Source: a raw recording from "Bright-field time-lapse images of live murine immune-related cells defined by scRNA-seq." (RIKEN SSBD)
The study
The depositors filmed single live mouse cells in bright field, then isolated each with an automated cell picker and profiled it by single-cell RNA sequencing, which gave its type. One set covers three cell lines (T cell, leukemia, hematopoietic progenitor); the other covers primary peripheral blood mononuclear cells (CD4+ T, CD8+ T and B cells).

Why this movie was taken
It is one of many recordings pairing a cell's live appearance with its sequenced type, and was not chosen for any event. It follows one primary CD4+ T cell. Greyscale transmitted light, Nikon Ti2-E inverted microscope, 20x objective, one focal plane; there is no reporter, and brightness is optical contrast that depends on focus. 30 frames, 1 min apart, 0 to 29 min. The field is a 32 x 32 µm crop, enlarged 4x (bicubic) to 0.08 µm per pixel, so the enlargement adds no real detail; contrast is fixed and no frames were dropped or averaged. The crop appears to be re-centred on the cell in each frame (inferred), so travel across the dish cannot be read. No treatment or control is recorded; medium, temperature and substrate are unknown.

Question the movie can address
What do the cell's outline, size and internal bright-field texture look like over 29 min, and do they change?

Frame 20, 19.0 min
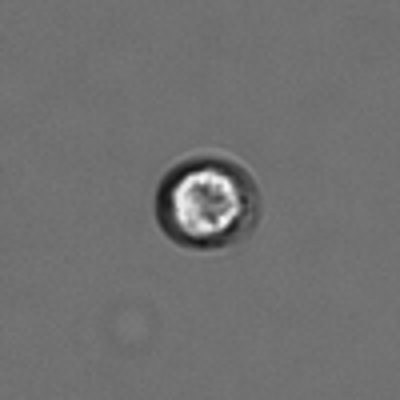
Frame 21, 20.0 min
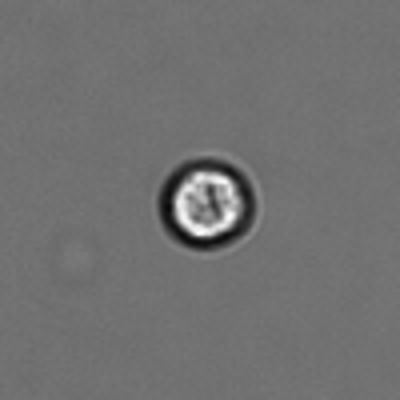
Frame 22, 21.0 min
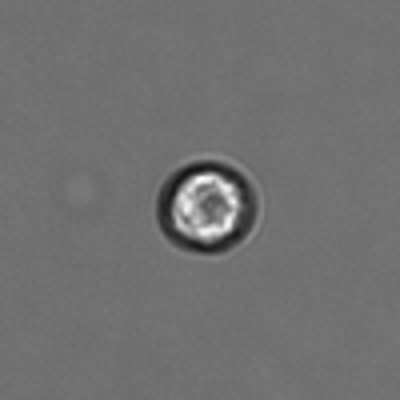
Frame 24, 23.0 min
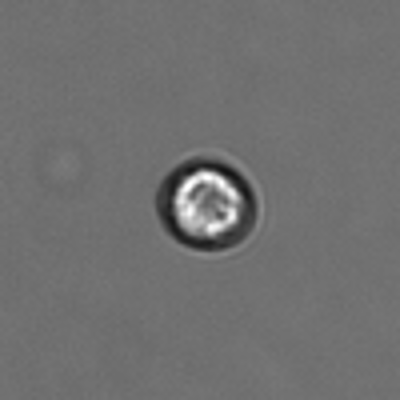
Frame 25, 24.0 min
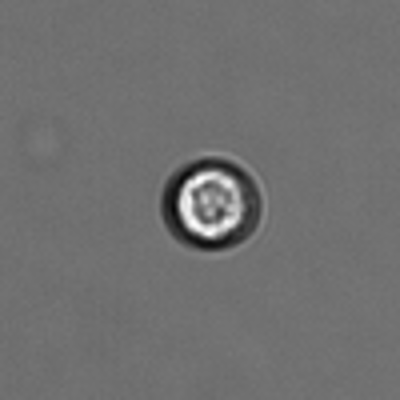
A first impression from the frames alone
A faint ring passing the cell may show hidden travel, and its steps roughly match how much the interior changes. The frames show a faint ring about 5 µm wide entering near the cell at 18 min and leaving after 25 min. By eye, it moves relative to the cell by about 5, 7 and 5 µm per minute from 18 to 21 min, about 1.5 µm per minute from 21 to 23 min, then about 2.5 to 3 µm per minute. The interior was replaced during the large steps, held during the two smallest (21-23 min), and was mostly replaced when the steps grew again. By geometry, a sphere 8 µm wide rolling without slip turns about 70 degrees over 5 µm but only about 20 degrees over 1.5 µm. The large early steps run mostly across the axis through the recurrent pale flank, so rolling would turn the cell about that axis and leave the pale flank in place while the interior changes. Inference: if the ring is fixed in the light path or dish, the re-centred crop hides a drifting, rolling cell. Against this, the ring seems to hover near the crop edge from about 11 to 18 min while the interior is still mostly replaced, the step directions vary, and only about seven intervals can be used. The ring may itself be drifting debris.

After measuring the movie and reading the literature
Camera dirt reveals a cell's hidden drift
The faint ring passing the T cell is a fixed blemish in the microscope's light path, and it shows that the re-centred crop hides about 70 µm of drift across the camera; the cell's interior looks just as changed from minute to minute when that drift pauses, so rolling is not needed to explain the changes.

Two tests cannot be run here. The crop has no dish-fixed landmark, so movement of the cell and movement of the dish cannot be told apart; and one focal plane per minute cannot separate rolling, tumbling and organelle motion.

A faint ring slides past a round mouse CD4+ T cell from 18 to 25 min. The first reader suspected hidden travel, and rolling that replaces the interior during large steps. Hidden travel is right in camera coordinates; the link to the interior is not supported.

The ring's steps (5.4, 7.1, 5.4, 1.3, 1.4, 2.4, 3.3 µm per minute) match the eye estimates. The faint background mottle moves with it, and registering that mottle gives the crop's movement in 29 of 29 intervals, with or without the ring. In those coordinates the ring stays put to about 0.2 pixel. The stitched background, ring included, matches that of a B cell on another plate (correlation 0.85; 0.82 without the ring). So the ring is a blemish in the light path or camera. Only one of 15 movie pairs overlapped detectably, so this identity rests on two movies.

The path runs about 72 µm net: drift, a hold from 3 to 17 min within about 1 µm, then drift again. Five of six movies share a down-right direction, which favours fluid or stage drift over migration.

During the 14 hold intervals, aligned interiors of consecutive frames (0.48-0.50) are no more alike than frames at least 8 min apart (0.45), and no more alike than during travel (0.54-0.55). Across all 29 intervals similarity does not track displacement (unaligned rho -0.09 to -0.26; aligned about 0), and 0 of 4 other round-cell movies show the predicted negative relation.

Some measurements do favour the first reader. The ring window gives rho -0.71 (p 0.07), neighbouring windows reach -0.93, the late drift gives -0.59 (p 0.042) at one of two radii, and one rotation-allowed variant gave -0.40 over all intervals (p 0.03). After correcting for window choice by permutation, p is 0.07-0.42. Partial rolling during late drift is therefore possible but unproven. Similarity is also sensitive to a one-pixel misalignment or a 20 degree turn.

Processing matters: re-centring of the crop itself makes the fixed blemish appear to travel. Enlargement adds no detail, and no frames were averaged or dropped. Single-plane focus change could contribute to the interior change.

The nearest method opened, PMC11355451, aligns full-field time-lapse frames; PMC5349612 reads rotation from the interior of rolling cells. What is left as new is practical: paths in this archive can be recovered without the uncropped films.

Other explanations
MISSING TESTS FIRST: no dish-fixed landmark is available in this crop, so cell motion and dish motion cannot be separated; no faster frames or focus stack exist, so roll, tumbling and organelle motion cannot be separated.

1. No-slip rolling drives interior change. FOR: the late-phase correlations listed in observation_details (rho up to -0.93 in a chosen window; -0.59, p 0.042 for 17-29 min at one radius). AGAINST: nothing over 29 intervals; full turnover in the hold; no consistent texture shift along travel (main 0.09 +/- 0.22 px, n 16); 0 of 4 other round-cell movies show the negative relation (rho 0.07, 0.54, -0.05, 0.08). As main cause: 0.05; as a contributor during drift: 0.2.

2. Ring is drifting debris: rigid with the background, and present on another plate. 0.01.

3. Travel is stage or dish drift rather than cell motion. FOR: 5 of 6 movies (plates 2-5) share a net down-right direction. AGAINST: the two plate-5 movies' steps are uncorrelated (rho -0.23, -0.08), which counts only if filmed together (unrecorded). 0.35. Passive fluid drift with sticking: 0.5. Active migration of this round cell: 0.15.

4. Roll axis through the pale flank. FOR: in 4 of 5 cells the mean rim angle is within about 25 degrees of perpendicular to large steps. AGAINST: in 0 of 5 does true step pairing beat within-cell shuffling (p 0.37-0.87), and the flank keeps its angle in hold and motion (-16 and -12 degrees). 0.07.

5. Misalignment or in-plane turning. A 1 px shift gives 0.58 and a 20 degree turn 0.56. Subpixel alignment raises similarity but raises the distant-frame baseline too. Contributes; does not explain the lack of a displacement link.

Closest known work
Nearest opened, method: PMC11355451 (passages) aligns time-lapse frames from image content to remove stage drift, including Nikon bright-field. Same: displacement from image content. Differs: full fields; it does not recover a re-centred cell's path from fixed dirt.

Nearest opened, biology: PMC5349612 (passages) tracks rotation of rolling HL-60 cells from intracellular dark-field spots under shear. Same: interior pattern as a rotation readout against translation. Differs: there the pattern was followed and repeated; here it is lost between frames and unrelated to displacement overall.

PMC8508806 (passages): intracellular dynamics in Jurkat T cells, 0.3 s frames, with bright-field homogeneity. Same: internal motion in stationary T cells. Differs: attached line, myosin II inhibition, fluorescence for dynamics.

PMC10562802: abstract opening only, context.

Left as new: only the practical point that crop paths in this archive can be read from its fixed background.

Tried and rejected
Display gain of 3 saturated the background. A 28 px search range failed on the first three intervals; a full masked FFT search replaced it. Fourteen of 15 background pairs gave no significant overlap. Nominal correlations that do not hold across metrics: main -0.40 (p 0.03), main late phase -0.59 (p 0.042), and the opposite sign in plate4_23, 0.54 (p 0.002) and plate3_2, 0.43 (p 0.021). A circular-shift test of the best 7-interval window gave p 0.03 in one of four variants (others 0.31-0.52). The flank-perpendicular idea failed within cells. The toy sphere is only a guide. The ring in plate2_15 at 24-25 min was mis-tracked at the crop edge; its stitched position was used instead.

